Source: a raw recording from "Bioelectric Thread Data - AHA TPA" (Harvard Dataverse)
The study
The authors make bioelectric threads, fibrin threads seeded with human iPSC-derived cardiomyocytes (WTC-GCaMP6f line), meant to carry excitation between pieces of heart tissue. Here the left ventricle of an isolated, Langendorff-perfused healthy rat heart is filmed with suture 3 stitched in. Left: raw fluorescence (grey, inferred to be the green camera). Right: dF/F, 0-10%, square-root scale, black-purple-orange-pale yellow, against a 4 s running baseline, lightly smoothed, damped in dim areas. The channel mixes GCaMP6f calcium (human cells only) with a weak di-4-ANEPPS voltage signal from the rat heart (1-2%, brighter on depolarisation).

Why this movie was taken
One of repeated, non-independent trials on one heart that received three sutures in turn, made to test delivery of threads by suturing. View logged as "OtherSide", as attempted pacing; electrode site not recorded (probably the suture). Eight trigger pulses: 0.54 s, then every 2.000 s; a stimulus does not imply a response. 546 frames of 30 ms (averaged from 1 ms), 0-16.38 s; about half the frames are distinct. About 33 µm per raw pixel, enlarged 3x. Motion is not corrected, contraction-blocker use is unrecorded, and glow beside tissue can be scattered light.

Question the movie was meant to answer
Does fluorescence change in the field, where, and does its timing relate to the pulses?

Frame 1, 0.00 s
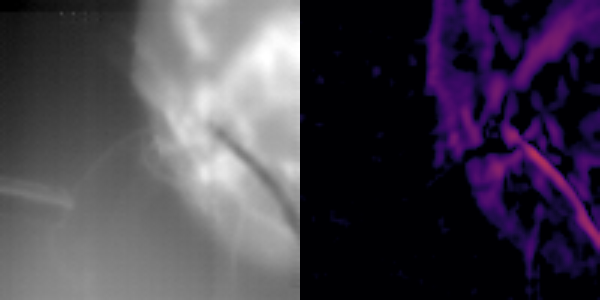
The left ventricle of a perfused rat heart fills one side of the view, and its wall carries suture 3. In a living ventricle, sodium current depolarises each myocyte, gap junctions pass the excitation on, and calcium entry with release from the sarcoplasmic reticulum drives contraction. The thread's human cardiomyocytes should do the same if they are alive and excitable, and GCaMP6f would report their calcium as a rise over tens to hundreds of milliseconds. Rat muscle carries no GCaMP, so it can contribute only a 1-2% voltage signal. The pulses will test whether either tissue responds in step with the stimulus.

A fine filament arcs from the wall into the bath and meets the tip of a pale rod. The rod is absent from an unpaced recording of this same view, so it is probably the pacing electrode and the filament probably a free length of suture; neither is recorded. The dark, curved strand on the wall is present in that recording too, so it is more likely a suture or surface vessel than a pacing lead.

At 0.00 s, before the first pulse, the strongest change follows that strand, with weaker bands along the tissue margin. This edge-following pattern probably reflects displacement, because shifting a dark strand over bright muscle mimics a large dF/F. The filament shows almost no change. One frame cannot establish rhythm or pacing.

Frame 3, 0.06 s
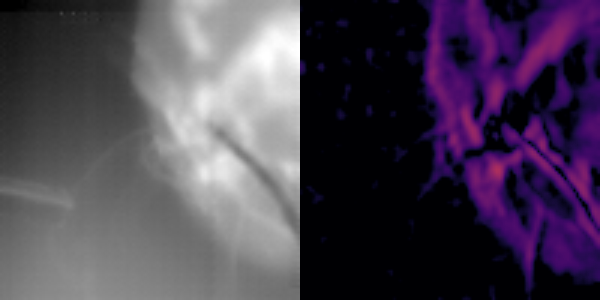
The ventricle fires on its own here, well before the first pulse at 0.54 s. At 0.03 s a weak, diffuse rise of about half a percent fills previously dark muscle in the lower wall and on the far side of the strand, while the bath does not brighten. A flash confined to muscle, spread across it within one 30 ms frame, fits di-4-ANEPPS reporting depolarisation, since sodium current can excite a whole region in that time.

By 0.06 s the strand's single bright line has split into two flanks around a dark core, and faint signal reaches past the margin near the filament's root. The wall has moved about 5 µm outward, toward the bath. Calcium released after the upstroke could have engaged the myofilaments, but the whole heart could equally be swaying, and one movement cannot separate the two. Calcium bound to GCaMP6f in a fixed strand should not rearrange like this in 30 ms, so the strand's signal is mostly displacement. The free filament shows no clear response.

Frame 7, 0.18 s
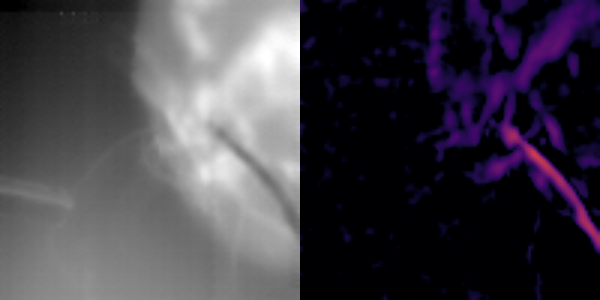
The ventricle's depolarisation signal is already spent, while its wall swings back inward, still well before the first pulse. The diffuse rise seen at 0.03 s is brief and has mostly gone within one or two frames. That brevity fits a short rat action potential, in which potassium currents restore the resting voltage quickly.

The edge-bound signal lasts longer because it follows position. The wall stays displaced toward the bath until about 0.12 s, then moves inward, so the margin fades and the strand's two flanks merge into one strengthening line by 0.18 s, much like the pattern at 0.00 s. The recoil could be relaxation, with SERCA clearing calcium from the myofilaments, or the return stroke of a passive sway. The single line therefore probably marks wall position, not a new calcium rise. The wall's signal also falls within about 120 ms, faster than calcium transients usually decay in iPSC-derived cardiomyocytes, which argues against GCaMP6f as its main source. The free filament again shows no clear response.

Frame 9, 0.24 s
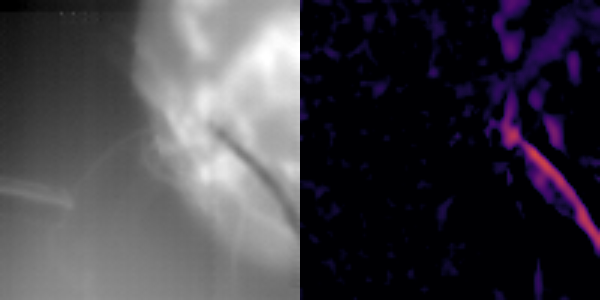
The ventricle's wall is reaching its innermost position, with no new depolarisation and the first pulse still 0.3 s away. It has come about 11 µm back from its outward extreme near 0.09 s, and it slows between 0.21 and 0.24 s, as a swing does at its turning point. Relaxing muscle recoiling after SERCA has cleared calcium could also slow like this, so the movement alone does not show which force is acting.

Position explains the whole pattern. The margin withdraws from the bath and its bands nearly vanish, while the strand's displaced edge keeps a strong single line with a weak flank beside it. No diffuse rise fills the wall, so nothing suggests a late voltage tail. A slow GCaMP6f transient could also hold steady for 60 ms, but the earlier splitting of the strand's line still favours displacement. Because the margin bands seen at 0.00 s are now nearly gone, the wall stood farther out then than it does now. The free filament remains silent.

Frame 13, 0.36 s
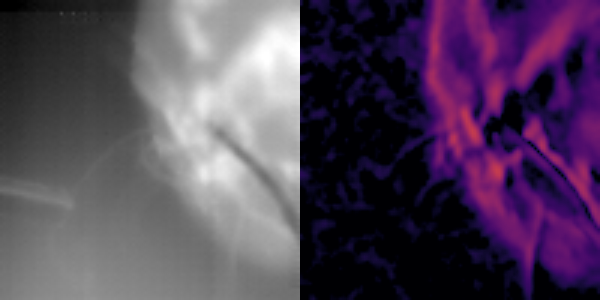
The ventricle fires a second time at 0.36 s, one cycle after 0.03 s and still before the 0.54 s pulse. A diffuse rise fills the lower wall and the far side of the strand in that single frame, as the first flash did, so di-4-ANEPPS is probably reporting another depolarisation. The interval of 0.33 s corresponds to about 180 beats per minute, plausible for an unpaced perfused rat heart, though two beats do not establish a rhythm.

The wall was already moving before this depolarisation. From 0.27 s it swings outward, the upper margin and the wall near the filament's root brighten, and the strand's line splits into two flanks around a dark core. It has travelled about 14 µm by 0.36 s. Contraction should follow excitation, so this activation cannot have started the movement; a passive sway of the heart, or a slow recoil from the previous beat, would fit better. Signal along edges therefore does not time the heartbeat, whereas the diffuse flash does.

The filament brightens faintly along its arc, perhaps tugged by the wall; a weak calcium signal is possible but barely exceeds bath flicker.

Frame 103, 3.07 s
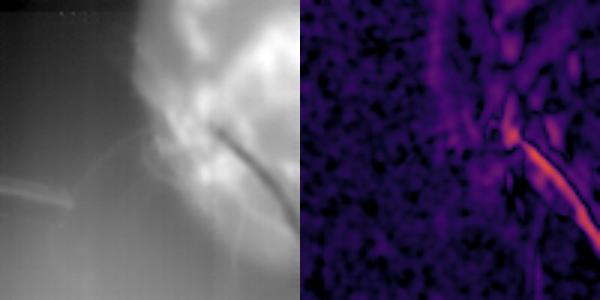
The ventricle keeps firing at a steady rate while its wall moves to a different rhythm. Diffuse flashes of depolarisation continue about every 0.33 s from 0.36 s, near 184 beats per minute, and two fall here, at 2.68 and 3.01 s. The first arrives as the wall swings outward and the second as it swings inward, so the same electrical event is paired with opposite movements. Contraction driven by each beat should keep a fixed relation to it, so most of this displacement is probably sway of the heart.

The wall reaches its outward extreme at 2.70 s, returns by about 2.85 s, makes only a small outward move near 2.95 s and comes inward by 3.07 s, leaving the strand's single line. This weak, uneven stretch is not a second beat or incomplete relaxation, because no extra flash accompanies it.

The pulses at 0.54 and 2.54 s shift no flash: each next beat comes on schedule, about 150 and 130 ms later. The strand's flanks trade strength with every movement, which again favours displacement over GCaMP6f calcium. The filament's faint glow disappears as the wall moves inward, supporting a passive tug.

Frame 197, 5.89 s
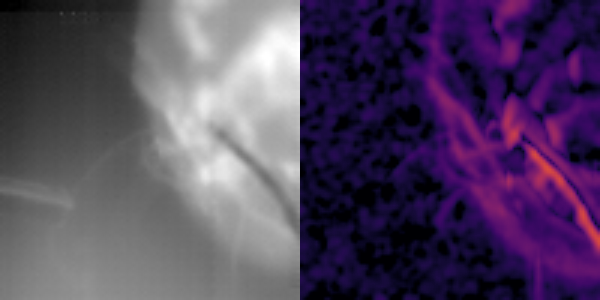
The ventricle fires on its own rhythm at 5.62 s and again near 5.95 s, and the 4.54 s pulse has left that rhythm unchanged. The first beat after that pulse comes about 80 ms later, exactly where the running 0.33 s cycle places it, and no extra beat appears.

The weak, diffuse rise at 5.62 s fills the wall for one frame while the bath stays steady, so it is probably di-4-ANEPPS reporting the upstroke rather than lamp flicker. The wall is already turning outward in that same frame. It swings about 27 µm from its innermost position near 5.57 s to its outermost near 5.71 s, and most of that reverses by 5.83 s. The near coincidence of beat and swing here is not evidence of excitation-contraction coupling: over this interval the large swings come about every 0.355 s, slower than the 0.33 s beats, so the two drift through every phase.

The strand's signal switches flanks as the wall passes through. The filament glows faintly near the outward extreme, again suggesting a passive tug rather than human-cell calcium.

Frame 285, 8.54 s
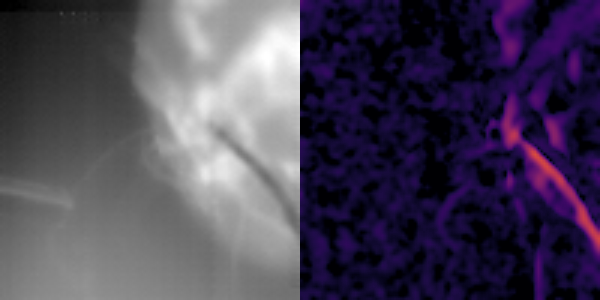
The ventricle keeps its own electrical rhythm, with its last beat at 8.24 s and none yet visible as the 8.54 s pulse arrives. Flashes of depolarisation have continued every 0.33 s throughout this interval, including one about 60 ms after the 6.54 s pulse, exactly on schedule. The pulse therefore neither advanced nor delayed the heart.

The flash at 8.24 s falls about halfway through an outward swing that began near 8.15 s, so the movement again starts before the excitation. The wall stays out from 8.30 to 8.36 s, then returns inward by about 8.48 s. The dimming at 8.48 s belongs to this inward position, between beats; the bath does not dim with it, so lamp flicker is unlikely.

A slower change also crosses this interval. Between about 7.0 and 7.4 s the whole visible wall shifts by about 15 µm along the strand's region and then creeps back, without any change in beat rate. Filling, perfusion or the heart's mounting could move it so. The filament again glows only when the wall is out, so there is still no separate human-cell calcium signal. Any response to this pulse must come later.

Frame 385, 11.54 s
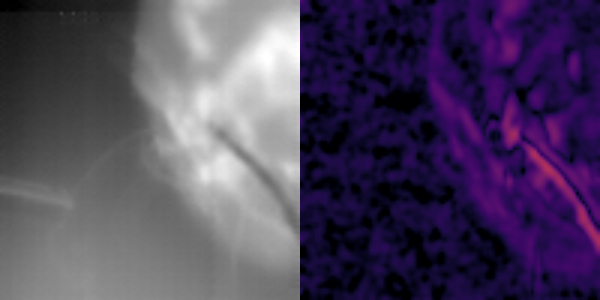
The ventricle still fires on its own, and the pulses at 8.54 and 10.54 s have not reset it. A flash of depolarisation follows the 8.54 s pulse within one frame, which alone could look like capture, but it falls where the running cycle had already placed it. The 10.54 s pulse comes just after a beat, and the next one arrives a full cycle later. Flashes run on to 11.18 and 11.51 s at 0.33 s intervals, near 184 beats per minute, as expected if an intrinsic pacemaker keeps driving the muscle.

The wall swings separately. It moves outward between 11.24 and 11.35 s, starting after the beat at 11.18 s, then drifts inward over the next 200 ms. That order resembles contraction and relaxation, but it is only the phase the two rhythms happen to have here. The brightening by 11.27 s belongs to this outward swing, since no flash falls there.

At 11.54 s the weak, diffuse signal in the lower wall and margin comes one frame after a beat and probably includes the end of its depolarisation. The filament again glows only during outward swings, giving no evidence of independent human-cell calcium.

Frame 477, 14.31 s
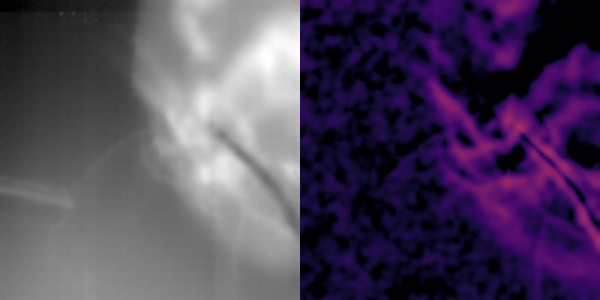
The ventricle goes on firing evenly while its wall moves weakly and irregularly. Flashes of depolarisation keep their 0.33 s spacing across this interval, with beats at 13.80 and 14.13 s, and the 12.54 s pulse moves none of them. No premature beat therefore explains the early-looking movement here, and incomplete calcium clearance by SERCA need not be invoked.

The wall stands inward near 14.07 s, swings outward through 14.13 s to an extreme near 14.19 s and is inward again by 14.31 s, a total of only about 12 µm. Swings since about 13.2 s have come at uneven intervals of roughly 0.2-0.45 s, at times shorter than the beat itself. The strand does not regain its single line because the wall is slowly shifting its mean position, not because the muscle stays contracted.

At the outward extreme, signal gained on the strand's far flank is paired with loss on its near flank, as expected of displacement toward the bath. The diffuse rise at 14.13 s falls on the beat and is confined to tissue, so it is probably depolarisation. The filament's arc is faintly visible at 14.31 s, past the extreme, loosening its link to the swing without establishing human-cell calcium.

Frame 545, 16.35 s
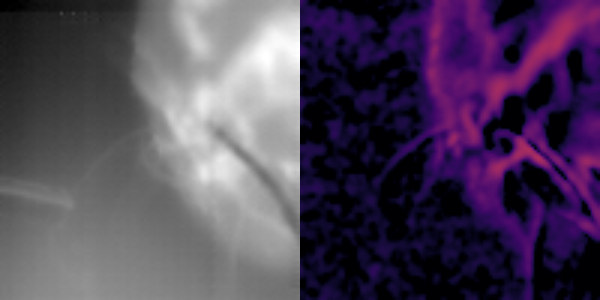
The ventricle fires one early beat shortly before the recording ends, then resumes its rhythm. Depolarisation flashes come on schedule until 15.42 s; the next appears at 15.63 s, only 0.21 s later, none marks the expected beat near 15.73 s, and the following one is at 16.05 s. The two intervals together nearly equal two normal cycles, so the pacemaker was probably not reset. That is the pattern of a premature beat with a compensatory pause, probably from an ectopic focus whose refractoriness blocked the next normal impulse. It comes 1.1 s after the 14.54 s pulse, so the pulse is an unlikely trigger.

The wall also makes a slow shift between about 15.1 and 15.5 s, much like the one near 7.2 s. Later it swings inward from 15.99 to about 16.14 s, right through the 16.05 s beat, and outward from 16.23 s, so movement and excitation remain separate.

When the wall is inward it and its adjacent halo dim while the distant bath hardly changes, pointing to displaced tissue and its scattered light rather than the lamp. The filament's glow vanishes and returns with a dark edge, as a tugged fibre would. Human-cell calcium remains undemonstrated, though not excluded.

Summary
The ventricle fires on its own throughout. In a living heart, sodium current and gap junctions spread excitation, and released calcium drives contraction. Here each excitation appears as a diffuse rise of about 0.5%, lasting one or two frames and confined to muscle, as di-4-ANEPPS would report depolarisation. These flashes recur every 0.326 s (184 per minute) from 0.03 s to the end. The one exception is an early beat at 15.63 s, followed by a pause.

The larger, edge-bound signal is movement. The visible wall and strand shift together by 10-25 µm either way, and margins brighten when the wall moves outward, toward the bath. In regular stretches (3.1-7.2 and 9.2-12.9 s) swings come about every 0.355 s, slower than the beats, and they keep no fixed phase with them; the beat-locked part is only 1-2 µm. So this is mostly sway, not beat-by-beat contraction, and its weak stretches (0.5-1.1, 2.5-3.1, 8.5-9.1, 13.0-15.2 s) are not arrhythmia.

The filament's faint glow mostly follows outward swings, so human-cell calcium was not demonstrated.

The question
Fluorescence changes in two ways: a brief flash across the wall at every rat beat (0.36, 5.62, 14.13 s), and larger changes along the margin, strand and faintly the filament as the wall sways (inward at 0.24 and 3.07 s). Neither follows the pulses. The delay from pulse to next beat drifts as 0.15, 0.13, 0.08, 0.06 and 0.01, then 0.29, 0.24 and 0.19 s, just as a free-running rhythm predicts; the prompt beat after 8.54 s is coincidence. Averaged over the eight pulses, the wall shows no slow calcium rise (0.02%, against chance variation of 0.1%), and neither does the outer filament, where a rise of 20% of its own light would have stood out.

The thread's cells can respond elsewhere: in two paced recordings of suture 3 in a different view, every pulse evoked a local rise of tens of percent peaking near 0.3 s, while the rat beats ran on unchanged. Here the responding part may lie out of view or the stimulus may not have reached it. Coupling of thread to muscle is not shown.

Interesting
1. One probable extrasystole occurs. The beats at 15.42, 15.63 and 16.05 s span nearly two normal cycles, so the pacemaker was probably not reset. It follows the 14.54 s pulse by 1.1 s and is probably spontaneous. I am fairly confident of the timing, not of its origin. An ECG with unaveraged 1 ms frames would show whether activation starts in the ventricle.

2. Sway and beating are dissociated. Uneven sway also occurs in the unpaced recording of this view. The wall also makes a slow shift near 7.2 and 15.3 s, about 8.1 s apart, and shifts with similar spacing occur in unpaced recordings of this and another view. Perfusion or mounting is therefore likelier than pulses or tone, but neither was recorded. Contraction may be largely suppressed. Record perfusion pressure and pump phase, and stop the pump briefly.

3. The filament may be the stimulated thread. It meets the tip of a pale rod that is absent from the unpaced recording, so the rod is probably the electrode. If so, the tugged length carries few responsive cells, or they were not captured. Raise the stimulus strength, move the rod along the fibre, and confirm the cells by histology.

